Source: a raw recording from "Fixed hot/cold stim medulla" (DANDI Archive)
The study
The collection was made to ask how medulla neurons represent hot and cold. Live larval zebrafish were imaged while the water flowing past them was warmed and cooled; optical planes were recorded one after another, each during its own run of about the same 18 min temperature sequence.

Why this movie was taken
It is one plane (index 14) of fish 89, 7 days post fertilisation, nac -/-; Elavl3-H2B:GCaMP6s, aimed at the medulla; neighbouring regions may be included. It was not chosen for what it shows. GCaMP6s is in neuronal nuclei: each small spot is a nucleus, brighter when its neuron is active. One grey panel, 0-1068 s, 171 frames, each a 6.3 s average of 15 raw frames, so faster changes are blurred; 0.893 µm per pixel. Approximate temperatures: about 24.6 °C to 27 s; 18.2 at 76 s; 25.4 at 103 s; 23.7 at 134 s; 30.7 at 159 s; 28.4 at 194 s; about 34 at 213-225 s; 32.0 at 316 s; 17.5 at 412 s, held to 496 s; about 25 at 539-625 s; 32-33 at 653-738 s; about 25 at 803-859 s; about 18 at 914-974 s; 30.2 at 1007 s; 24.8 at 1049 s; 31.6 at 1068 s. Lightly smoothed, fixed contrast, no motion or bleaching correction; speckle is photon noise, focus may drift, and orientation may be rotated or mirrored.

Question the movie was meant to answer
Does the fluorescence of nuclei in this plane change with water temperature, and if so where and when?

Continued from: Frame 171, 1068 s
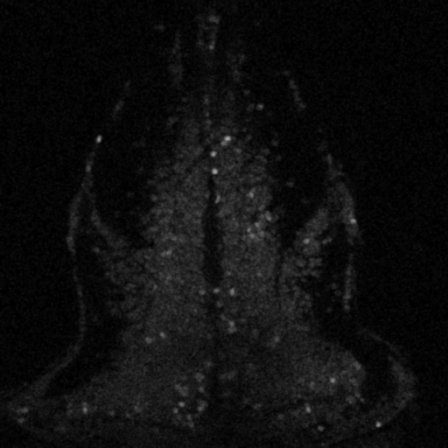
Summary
The medulla turns temperature input, probably relayed from somatosensory neurons, into activity that can shape swimming. In this plane it engages cold far more broadly than heat. Near 25 °C activity was sparse, with some tonic-looking medullary and midline cells (0, 603, 810 s). Each cooling (31–75, 345–414, 873–917 s) recruited both medullary halves, the broad end (perhaps cerebellum or tectum) and a lateral cluster that may be a cranial ganglion. Recruitment grew as cold deepened and, in the two longer episodes, accelerated between about 20 and 18 °C (396–414, 911–917 s). During the cold holds most neurons adapted, while columns in both halves and a central pair in the lateral cluster persisted to about 490 and 974 s. Rewarming silenced most of these. Brief flares of other cells near 24–25 °C (126, 534, 993 s) accompanied plane shifts and may be movement-linked. Heat recruited few, inconsistent cells (220–226, 666–678 s), and one broad-end side responded more to mild cooling from warm water than to heat. Slow nuclear calcium stretches all these responses.

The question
Partly: clearly for cold, weakly for heat. Fluorescence rose in many nuclei during all three coolings: bilaterally in mid-medulla, in the lateral cluster and at the broad end (75, 364–414, 873–917 s; compare 13–25 s). After the first, unheld cooling, regional brightness fell back along nearly the same temperature course (88 against 50 s), but many nuclei faded during the later holds, so level, rate and adaptation all contribute. Persistent cells at 440–490 and 936–974 s, dimmed by 509 and 980 s, suggest cold-level coding. Groups bright near 34 °C (220–226 s) and at 32–33 °C (666–678 s) are only candidate heat responses, because the plane jumped just before each. The rim brightened four- to fivefold in the first cooling, so some optical or focus contribution remains possible, but unequal time courses among neighbours argue against a purely optical cause. Other planes of this fish, recorded in separate runs, brightened most at the same cold phases.

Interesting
1. Paired columns near the spinal end joined the cold surge, peaked at 408 and 917 s, then mostly faded within about 20 s despite continuing cold, leaving two or three bright cells on one side. They may be motor or spinal-projecting neurons in a cold-triggered swim or struggle. In a neighbouring plane the columns surged at the same phases and pulsed twice in one of them, as separate bouts would. Recurrence: confident; motor role: a guess. Test with tail or motor-nerve recording, backfilled spinal-projecting neurons and cooling to graded end points.

2. One side of the broad end brightened when warm water cooled (182–201 s, from 31 to 28 °C) and dimmed when it rewarmed; both sides did so at 741–785 and 1030–1049 s. These cells may report falling temperature well above the cold range. Moderate to low confidence: they were also intermittently active in hot water. Test with repeated small steps from different starting temperatures in motion-corrected volumes.

3. Lateral-cluster neurons differ repeatably. A cell at the adjacent medullary edge peaked early in all three coolings, while a central pair outlasted both holds. This could be parallel early and sustained cold input. Moderately confident of the timing, unsure of identity. Test with a sensory-ganglion marker, then ablation while imaging the medulla.

